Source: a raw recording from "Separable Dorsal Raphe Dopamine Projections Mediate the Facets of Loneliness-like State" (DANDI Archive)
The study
The authors ask how dopamine input from the dorsal raphe, and 24 h of social isolation, affect the way central amygdala neurons represent social and non-social stimuli. DAT-Cre mice express the red-light-gated channel ChrimsonR or a tdTomato control in dorsal raphe dopamine neurons. They explore a three-chamber arena for 5 min, then for 10 min with an unfamiliar juvenile mouse under one cup and a new object under another.

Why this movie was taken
It is one of many sessions, recorded group-housed with or without red light, or after isolation. This is male C406 (ChrimsonR, intermediate rank), group-housed, red light off. Central amygdala neurons express GCaMP7f (brighter when active), imaged by a head-mounted one-photon miniature microscope through a GRIN lens in the freely moving mouse. Left: spatially filtered fluorescence. Right: the same field minus each pixel's 25th percentile in this clip. An outer ring is the lens rim and can flicker with motion; dark halos around active cells come from the filter. The movie was already band-pass filtered and motion-corrected. The clip is 0–59.7 s, 200 frames, each averaging 6 raw frames (about 0.3 s), starting 7.1 min into a 16 min recording, by protocol with juvenile and object present. Approach times and scale are not given. The excerpt was not chosen for any event.

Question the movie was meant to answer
Which central amygdala neurons, if any, change activity during the social and object phase without dopamine-axon stimulation, when and where?

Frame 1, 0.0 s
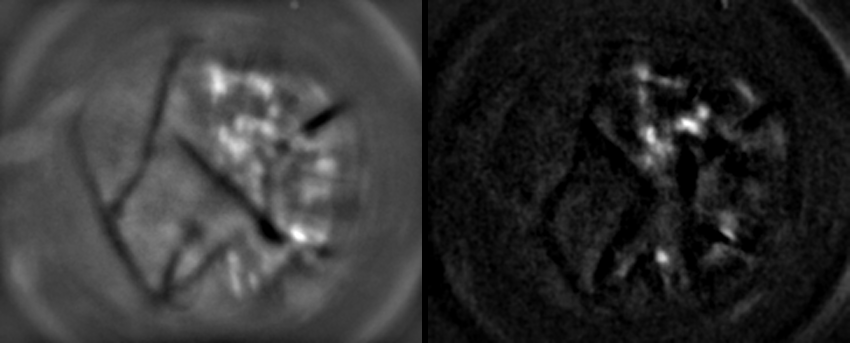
The central amygdala is a largely GABAergic nucleus, known from other work to use mutually inhibitory local circuits and projections to brainstem and extended amygdala to shape responses to salient events. Dorsal raphe dopamine axons innervate it and can adjust its excitability through dopamine receptors, probably along with co-released transmitters. Here the red light is off, so ChrimsonR is not being driven. Any dopamine arriving is the mouse's own release, and this session shows how the neurons behave near a juvenile and an object without added stimulation. When a neuron fires, calcium enters and GCaMP7f brightens, outlasting the spikes by a fraction of a second or more.

Labelled neurons crowd one side of the lens field, while the other side shows mainly blood vessels, dark because haemoglobin absorbs light. Activity is already under way and uneven. A cluster between the long oblique vessel and the short dark one stands well above its own clip baseline, as do a cell or two farther out and a compact, isolated cell on the opposite side of the oblique vessel. Many neighbours that look bright in the filtered view barely exceed baseline, so their brightness probably reflects steady expression or resting calcium. One frame cannot say whether the active cells are rising or decaying, or what the mouse is approaching.

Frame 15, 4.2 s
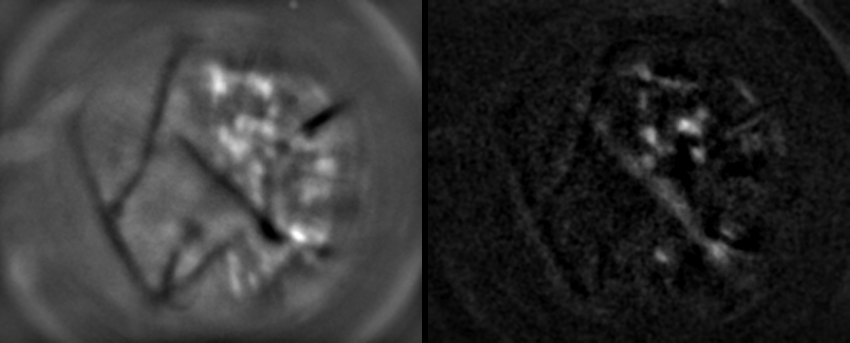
The active neurons are winding down at different rates while others join, so the population is changing membership rather than rising or falling as one. The isolated cell across the oblique vessel loses nearly half its signal in four seconds, and the brightest central cells dim but stay above baseline. These smooth declines outlast what GCaMP7f shows after a single brief burst, so they could reflect dwindling firing or slow calcium clearance after an earlier strong burst; the trace alone cannot separate the two.

A neuron just below the bright central pair switches on at about 1.5 s and remains elevated. Another, farther up the cluster, starts within about 0.3 s of it, peaks at 2.1 s and has lost roughly two-thirds of its signal by 4.2 s, more like a short burst. Onsets this close leave room for a shared drive, with the different durations set by each cell's own firing or calcium handling.

The oblique vessel's late brightening is not neuronal: other vessels change too, so tissue movement, focus or blood-volume changes are likelier.

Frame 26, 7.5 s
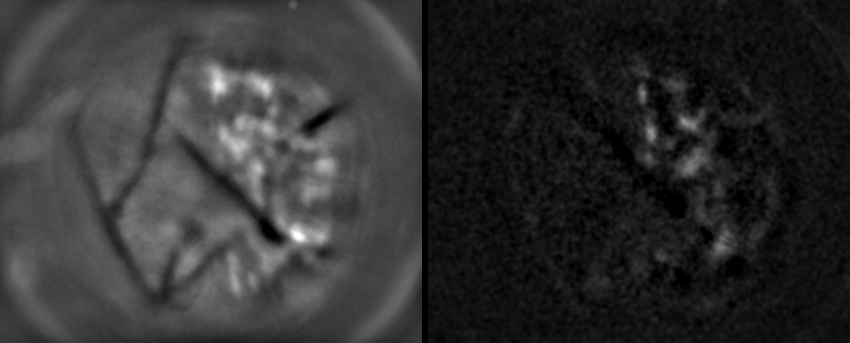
A second set of neurons comes on together while the first persists at a lower level. Until 6.3 s the central cells mostly hold or slowly dim, and the isolated cell across the oblique vessel has lost about 60% of its starting signal in one smooth decline. Between 6.3 and 6.9 s, a neuron farther up the cluster, a broad patch below the central pair and a group near the oblique vessel's lower end all rise, and all remain up at 7.5 s.

This near-simultaneous onset suggests a common input or release from shared inhibition, unlike the gradual decline before it; without the mouse's position, neither can be tied to the juvenile or object. The patch's soft outline suggests several overlapping cells, out-of-focus cells or neuropil. It overlaps the neuron that came on at 1.5 s, whose own signal is hard to separate.

Vessel contrast keeps reversing, consistent with motion or blood-volume changes, which makes the group beside the vessel the least certain.

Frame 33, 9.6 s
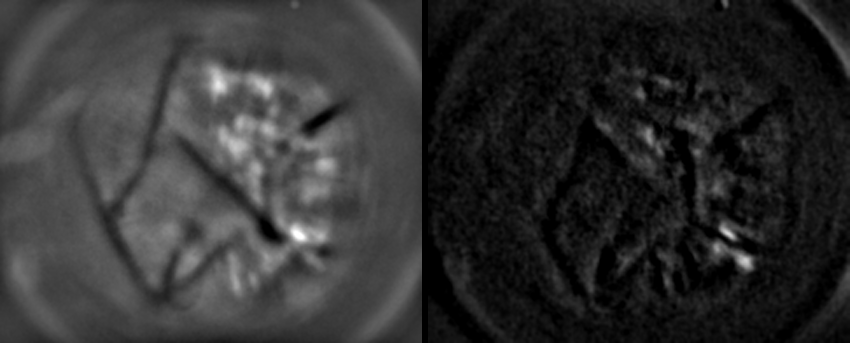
The synchronous episode is ending: the neurons that rose together after 6.3 s lose calcium signal. The broad patch dims most of the way between 7.5 and 8.4 s and the cell farther up the cluster more slowly, starting before the field becomes unstable, so at least the start of this decline is probably neuronal. A central neuron beside the oblique vessel stays above baseline to 9.6 s. A faint spot between the patch and the vessel's lower end appears by 8.1 s and lingers, perhaps another cell joining.

From 8.4 s the tissue has probably shifted slightly under the lens, as when the animal moves its head: vessels and lens rim all gain paired bright and dark edges. The streak beside the vessel's lower end follows those edges, so I would not call it firing. The rounded spot just outside it is different. It climbs steadily from about 8.4 s to rival the streak by 9.6 s, far more than so small a shift could produce, so it is probably a neuron starting to fire. The group near that vessel is still weak evidence for the shared onset at 6.3–6.9 s; the other two sites carry it.

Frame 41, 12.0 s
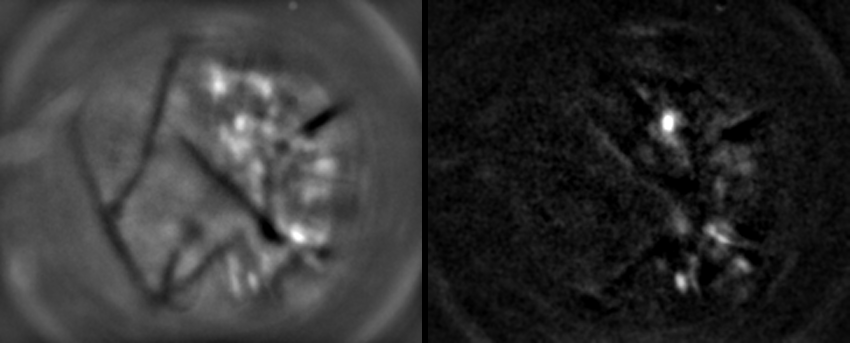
One central neuron enters a strong, sustained bout of activity while most of its neighbours stay quiet. It lies in the cluster between the oblique and short vessels, just beyond the cell that was still active at 9.6 s. Its GCaMP7f signal is barely above baseline at 9.9 s, visible by 10.5 s, and climbs to 12.0 s. GCaMP7f rises faster than this after a brief burst, so firing is probably continuing or accelerating as calcium accumulates. The neighbour holds until about 11.4 s and dims only as the central cell peaks; the filter's dark halo reaches it, so this dimming cannot be read as inhibition between the two.

A compact spot below the oblique vessel's lower end rises from about 11.1 s, is clear by 11.7 s and brighter at 12.0 s. It is probably another neuron joining, although streaks and vessel edges lie close by.

Beside the vessel's lower end, the outer rounded neuron peaks near 10.2 s and then declines smoothly, while the paired vessel edges weaken only around 11.1 s. The different timing supports a bout of firing there separate from the tissue shift.

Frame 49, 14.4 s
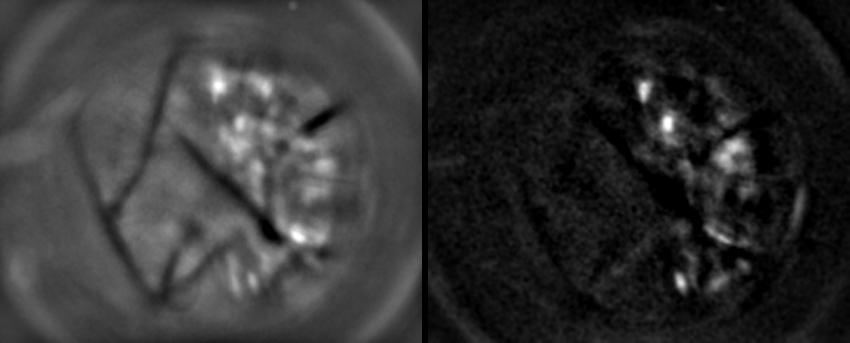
The active ensemble is widening: the central neuron stays strongly active while another neuron and then a small group join it. The central cell's GCaMP7f signal holds near its peak until about 13.5 s and is about a quarter below it by 14.4 s, so its firing has probably passed its maximum. A neuron near the upper edge of the cluster emerges by 12.9 s, strengthens by 13.5 s and stays up. It sits against one of the brightest cells in the filtered view, whose own steady brightness had not meant activity.

Just below the short vessel, a patch that is already faintly raised at 12.0 s climbs gradually, then more steeply to 14.1 s, and resolves into lobes, probably several neighbouring neurons. Their staggered recruitment suggests separate or gradually building inputs. The tissue may shift late, as vessels and rim change, so some of the patch's final gain is uncertain.

The compact spot below the oblique vessel's lower end peaks near 12.6 s and then fades smoothly while vessel contrast reverses, strengthening the case that it is a neuron.

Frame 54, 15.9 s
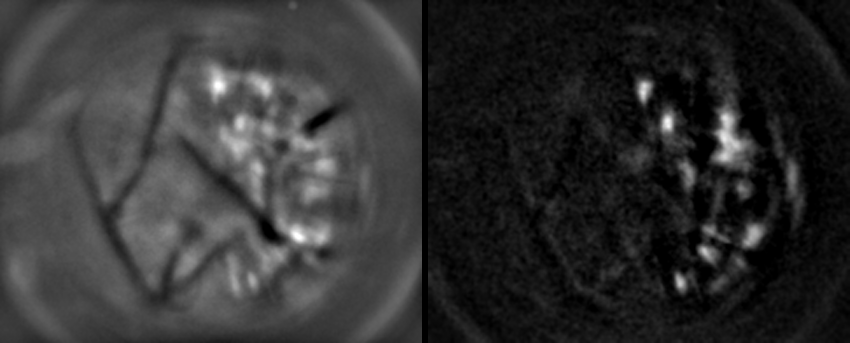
The recruited ensemble shifts toward the lower cluster while the earlier members stay up. The upper-edge neuron and the central neuron both remain well above baseline, dimming slightly. Beyond the oblique vessel's lower end, a rounded neuron emerges at 14.7 s and climbs steadily to 15.6 s, then holds. Because the streak beside it fades over the same period, the rise is hard to explain by movement alone and is probably calcium accumulating during sustained firing. A second compact spot just below the streak appears more abruptly, faint at 15.3 s and clear by 15.6 s. Such staggered joining again fits separate or progressively building inputs better than one synchronous drive.

The patch below the short vessel stays active. A spot above it brightens from about 14.7 s, and from 15.3 s a compact neuron between the two lights up within about half a second, becoming one of the strongest signals in the field and joining them into a column. It lies at the short vessel's inner end, so shifting vessel contrast may blur its outline, but the rise is much larger than the tissue's small movement would produce.

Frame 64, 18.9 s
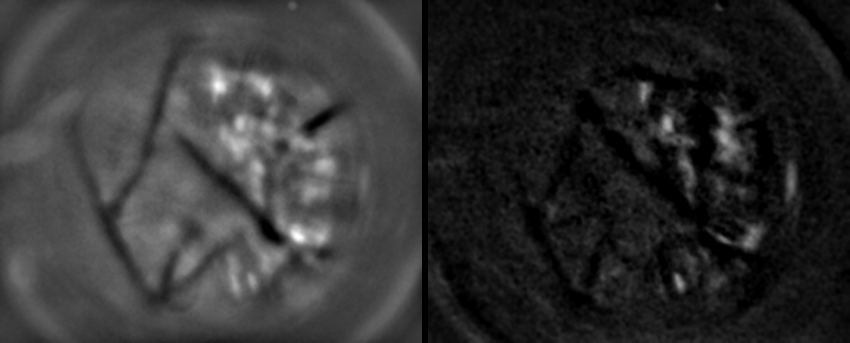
The recruited ensemble is now winding down cell by cell, with one last brief addition. The compact neuron just below the streak drops out first: it is dimmer by 16.5 s and nearly at baseline by 17.4 s, so it probably fired only a brief burst. At the upper edge, the neuron active since 12.9 s is already declining when a second neuron immediately below it jumps up within one frame at 16.5 s and then fades, stretching the two into one elongated signal. The patch and the column joined to it are brightest at about 16.2 s and then dim, and the central neuron dims alongside them.

The decline times differ widely, from about 1.5 s in the compact neuron to several seconds in the central and rounded cells. Tapering firing, through waning input or growing local inhibition, could explain this, but so could cells that clear calcium at different speeds after similar bursts.

The rounded neuron beyond the oblique vessel's lower end fades slowly, and an elongated cell below the central neuron barely changes. From 17.4 s the vessels darken, so a focus or blood-volume change may exaggerate the shared decline, but the unequal timing argues against it being the whole cause.

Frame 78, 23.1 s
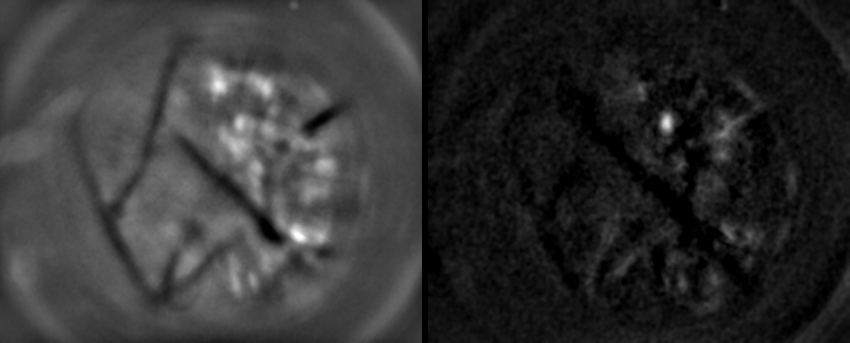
The ensemble keeps losing activity until one central neuron begins to fire strongly again. From 18.9 to 22.5 s, the central neuron, the patch below the short vessel and the rounded neuron beyond the oblique vessel's lower end slowly dim. The elongated cell, the most persistent earlier, now fades too, leaving mainly its upper end by 21.6 s. These declines over several seconds may be tapering firing or slow calcium clearance, and their smooth course does not distinguish the two.

Between 22.5 and 23.1 s, the central neuron nearly doubles its signal and becomes the brightest active cell. It climbs as steeply as it did after 9.9 s, but from a raised starting level, so this looks like the same kind of bout beginning again. Vessel contrast flips at the same time, but a compact rise while neighbours stay level or dim is difficult to attribute to focus alone. An input selective for this cell, or its release from local inhibition, could explain it.

The patch's remnant is now branched and continuous with the short vessel's edge, so continued firing there is uncertain.

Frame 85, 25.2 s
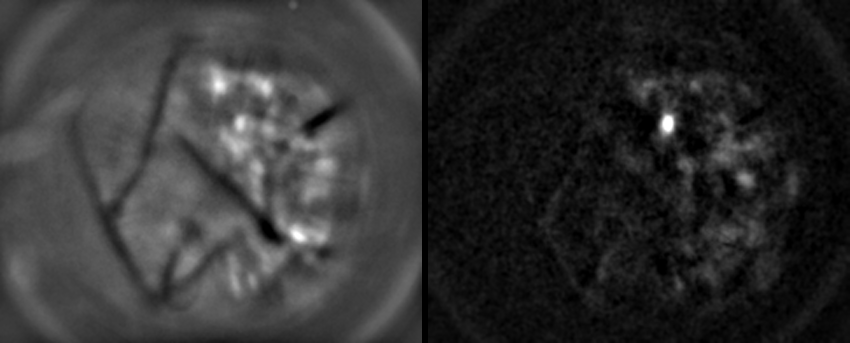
The central neuron turns its onset into sustained, nearly solitary firing, and the surrounding cluster brightens only at the very end. Its GCaMP7f signal keeps climbing from 23.1 to about 24.3 s and then sits on a plateau to 25.2 s, while neighbours remain weak. A plateau means calcium entry is keeping pace with clearance, so spikes probably continue well past the onset. Such selectivity fits a strong input to this cell, perhaps with its neighbours held down by inhibition, although the filter's dark halo also darkens the surroundings and the frames cannot show inhibition.

Between 24.9 and 25.2 s, a compact neuron beyond the short vessel's inner end appears, together with diffuse signal around that end and more weakly in the upper and lower cluster. This may begin another shared recruitment, but it occupies one frame and the short vessel darkens simultaneously, so movement or focus could contribute; the compact cell is the strongest candidate. The branched remnant faded with the vessel's bright streak beforehand, so much of it was probably not firing.

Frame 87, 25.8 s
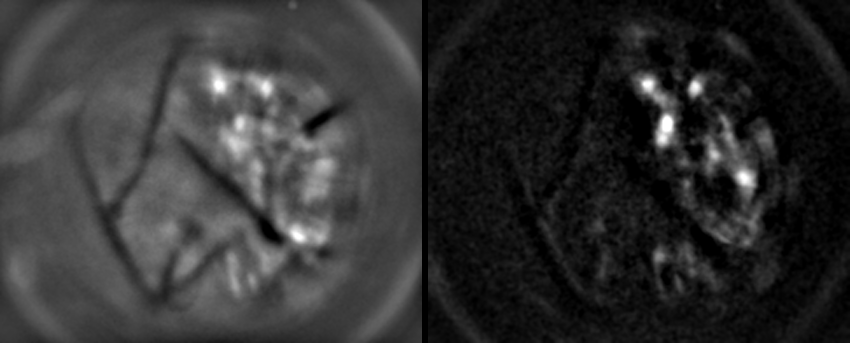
The cluster has shifted from near-solitary firing by one central neuron to shared activity within about half a second, so the late brightening at 25.2 s was the start of a real recruitment. The compact neuron beyond the short vessel's inner end strengthens through 25.8 s. Two upper-edge neurons rise with it, starting within a frame of each other, and a cell touching the lower side of the still-intense central neuron becomes distinct. Another small spot between the central and compact neurons sharpens last. Near-synchronous onset across separated cells suggests a common excitatory input or a release from shared inhibition, and any local suppression around the central neuron was evidently brief.

Vessel edges and the lens rim change too, so movement or focus probably contributes to the thin strands and the curved band near the oblique vessel's lower end. Focus alone fits the compact cells poorly, since the brightly labelled group at that end rises only weakly. The bridge from the upper edge to the central neuron has its own compact peak, so it probably contains another cell as well as overlap or neuropil.

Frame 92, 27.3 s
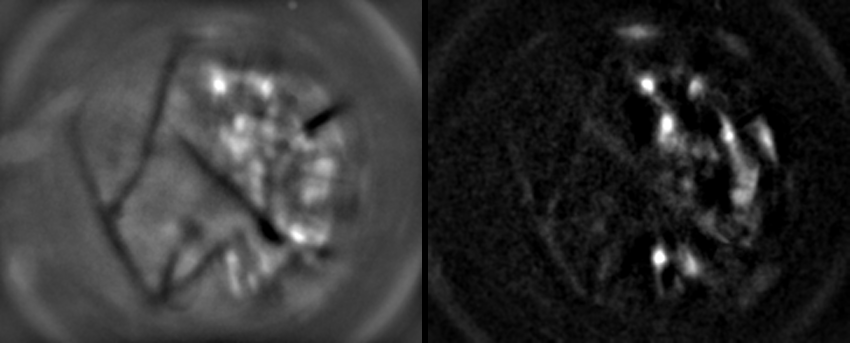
The shared activity is being redistributed: some recruits drop out while neurons across the oblique vessel join. There, a compact cell rises steadily from faint at 25.8 s to intense by about 27.0 s and holds, and a neighbour beside it becomes distinct at 27.0–27.3 s. It lies exactly where the isolated cell was active at the start, so it is probably the same neuron. The gradual climb suggests continued firing, and joining about a second after the main cluster fits spreading or separate inputs better than one instantaneous drive.

Within the cluster, the small spot between the central and compact neurons fades into weak, diffuse signal, and the central neuron's lower companion dims, so both bouts were probably brief. The upper-edge and central neurons remain well above baseline.

The compact neuron loses its sharp peak as signal spreads through the patch around it, probably as it slows while neighbours become active. Two elongated signals beside the short vessel climb together to a peak near 27.0 s. The inner one lies where a neuron was active at 16 s. Both rise far more than the tissue's small movement would produce, so they are probably neurons whose outlines are stretched near the lens edge.

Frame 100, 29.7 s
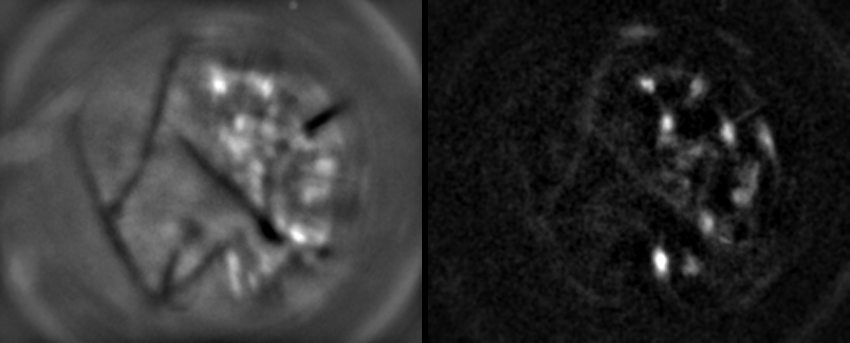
The shared episode is winding down unevenly, leaving a few neurons active while more join. The upper-edge and central neurons dim gradually but stay above baseline, and the patch below the short vessel fades more clearly. These declines may reflect tapering firing or slow calcium clearance. Across the oblique vessel, the compact cell remains intense as the neighbour beside it fades. From about 28.2 s its signal also lengthens, because a second neuron overlapping its lower end brightens to nearly the same level by 29.7 s. The first pair joined close together but are now separating, which fits cell-specific input or inhibition, or different calcium clearance, better than a drive they fully share.

Beside the oblique vessel's lower end, diffuse signal resolves into a compact spot by 28.2 s and persists to 29.7 s. The streak next to it comes and goes, so this is probably a neuron starting sustained firing, though the vessel edge leaves some doubt.

The inner elongated signal beside the short vessel loses its tail toward the patch but keeps a compact core, as expected if a neuron lies there.

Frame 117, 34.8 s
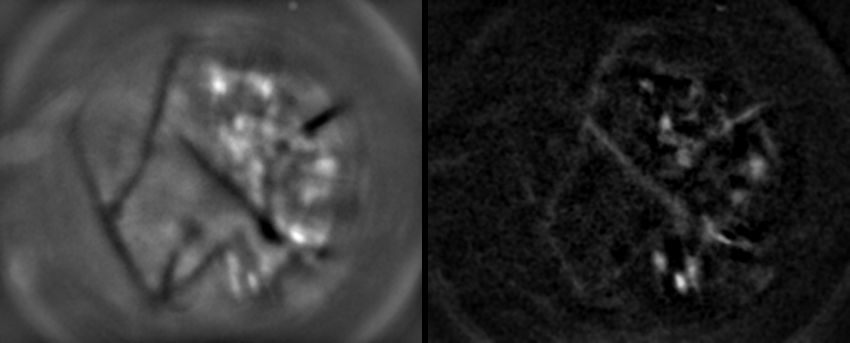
Different neurons take over across the oblique vessel while the main cluster continues to wind down. The compact cell there and the neuron overlapping its lower end stay intense to about 31.5 s, then fade steadily. By 33.9 s the previously faint neighbour has brightened again and another neuron has appeared just below them, becoming the brightest there by 34.8 s; it lies where a compact neuron was active at 11.7–18 s. The first cells had already lost about 40% of their signal before this one started at about 33.3 s, so separate inputs explain the change better than one cell inhibiting the other.

In the main cluster, the upper-edge and central neurons dim over several seconds. One cell just below the upper edge is distinct at 32.4 s but weaker by 33.0 s. It occupies the site that flared at 2.1 and 16.5 s, so it is probably the same neuron giving another brief burst.

At 32.4 s the vessel streaks nearly vanish, yet the spots beside the short vessel and the oblique vessel's lower end remain, strengthening the case that both are neurons. Both later fade into vessel-edge signal. A neuron at the outer side of the patch below the short vessel starts at about 33.9 s and strengthens to 34.8 s. Its rise begins before vessel contrast returns, which favours firing, and it nearly coincides with the new neuron across the oblique vessel.

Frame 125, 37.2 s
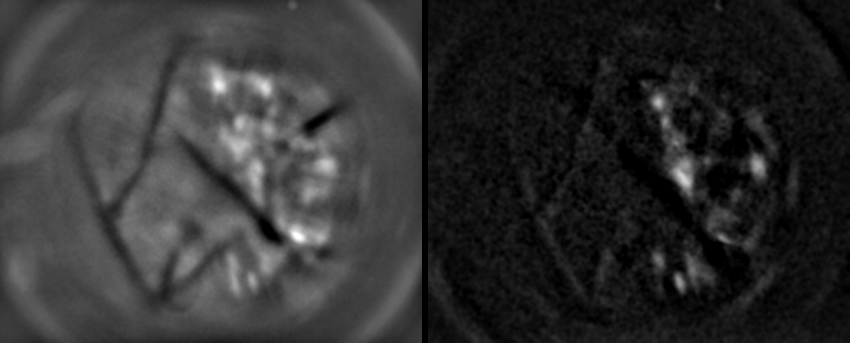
A new group in the main cluster becomes active, led by a column of tissue beside the oblique vessel, as the trio across that vessel quiets. The column is faint at 35.7–36.3 s, then brightens sharply by 36.9 s. By 37.2 s its signal is concentrated in a compact lower core, probably one or two strongly firing neurons with overlapping cells or neuropil above. This may include the elongated cell active earlier. A separate neuron farther up emerges at 36.9 s and is clear at 37.2 s, so these cells may share excitation or a release from inhibition. The oblique vessel darkens simultaneously, so movement or focus may exaggerate the rise, but the unequal growth of compact cores favours firing.

The trio dims gradually, through tapering firing or slow calcium clearance. The neuron at the outer side of the patch below the short vessel peaks near 36.0 s, after that vessel's streak has disappeared, which confirms that its rise was firing rather than a vessel edge.

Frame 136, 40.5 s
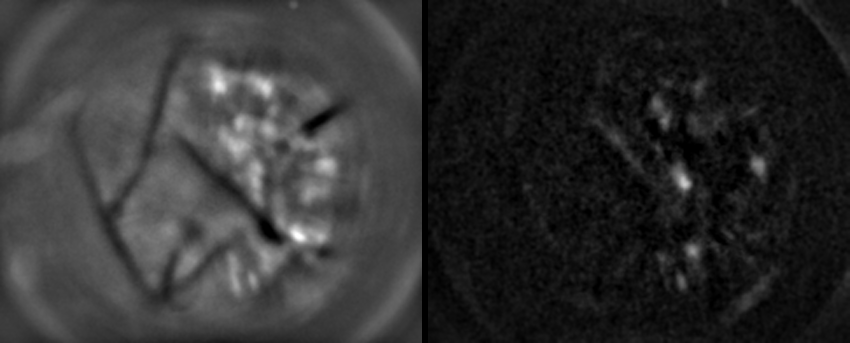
The new group contracts to a few persistently active neurons, and the whole population quiets without another broad recruitment. Beside the oblique vessel, the compact core stays bright through 38.4 s and then dims slowly while remaining the strongest signal at 40.5 s. The neuron farther up and the one at the outer side of the patch below the short vessel also decline gradually but stay above baseline. Falling firing rates and slow calcium clearance would both give such curves.

The tissue above the core loses most of its signal between 37.8 and 38.4 s, just as the vessel's dark shadow disappears. I probably gave that column too much weight as overlapping active cells, since movement or focus likely inflated it, but the core's survival supports genuine firing.

Across the vessel, the trio keeps fading. Close to it, diffuse signal gives way by 38.4 s to a compact spot that dims slowly, probably a neuron with its own bout, although the shift makes its onset uncertain.

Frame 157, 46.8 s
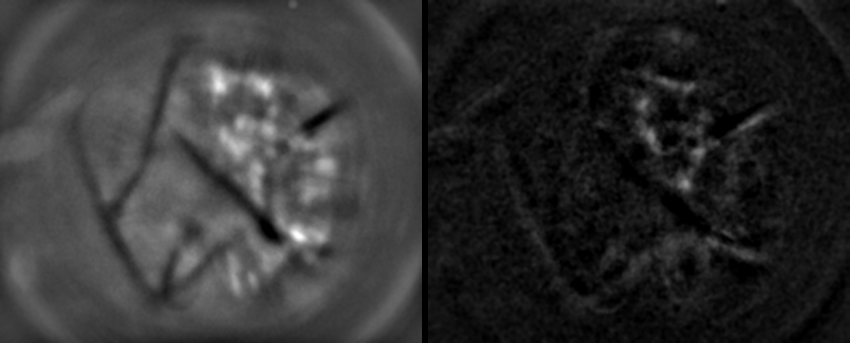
The population falls to its quietest state so far, then several upper-cluster neurons re-engage one after another. The neuron farther up and the compact spot across the oblique vessel lose most of their signal by 42.6 s. The cell below the short vessel declines slowly, then fades towards baseline by 45.6 s. The core beside the oblique vessel outlasts them. Its decline over more than six seconds could mean continued firing, through persistent input or its own excitability, or unusually slow calcium clearance; a small rise at 45.3–45.9 s suggests at least some new spikes.

At 45.6 s a compact neuron appears on the oblique-vessel side of the upper cluster, while vessel contrast is weak, which favours genuine firing. It is the site that flared briefly at 2.1, 16.5 and 32.4 s. Within about a third of a second a second compact neuron brightens off the short vessel's inner end, at the place of the cell that switched on at 1.5 s, and from about 46.5 s a third rises below the first. Both vessels now show strong dark shadows, so movement or focus probably inflates the strands between these cells, but three compact onsets within about a second make a small shared recruitment likely.

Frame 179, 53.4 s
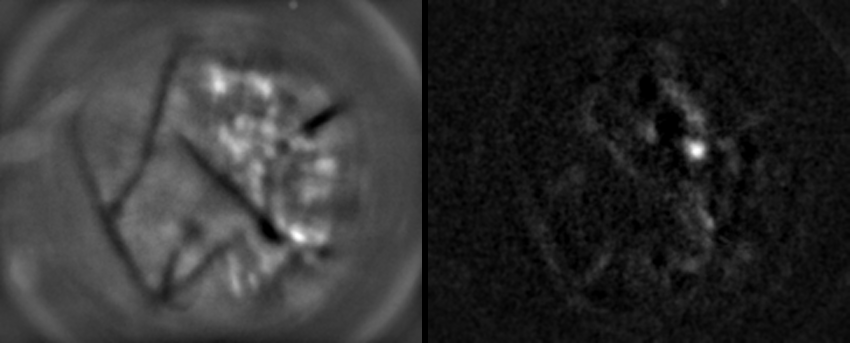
One neuron breaks the quiet with strong, selective firing while the longest-lasting signal finally drops out. The core beside the oblique vessel fades from 46.8 s and is almost lost by 51.3 s. A compact neuron just off the short vessel's inner end stays weakly active until 50.1 s, then becomes by far the brightest cell by 51.3 s and is still intense at 53.4 s. It lies where a neuron switched on at 1.5 s, so it is probably that cell responding again. The climb lasts about 1.5 s, longer than a single brief burst would give, so spiking probably continued through it, driven by a selective input or release from inhibition; the slow fall afterwards could be firing or clearance.

A neighbour just above brightens more modestly by 52.2 s, then blends into a diffuse band toward the upper edge, perhaps neuropil or several weakly active cells. Farther toward the oblique vessel, another neuron peaks near 48.0 s and slowly fades. Beside the oblique vessel's lower end, weaker signal returns from about 51.3 s at the site that was active at 29 s, although the vessel edge runs through it.

The strong bout starts from the neuron's weak activity since about 45.9 s: the spot stayed put and remains bright after the vessel streak fades.

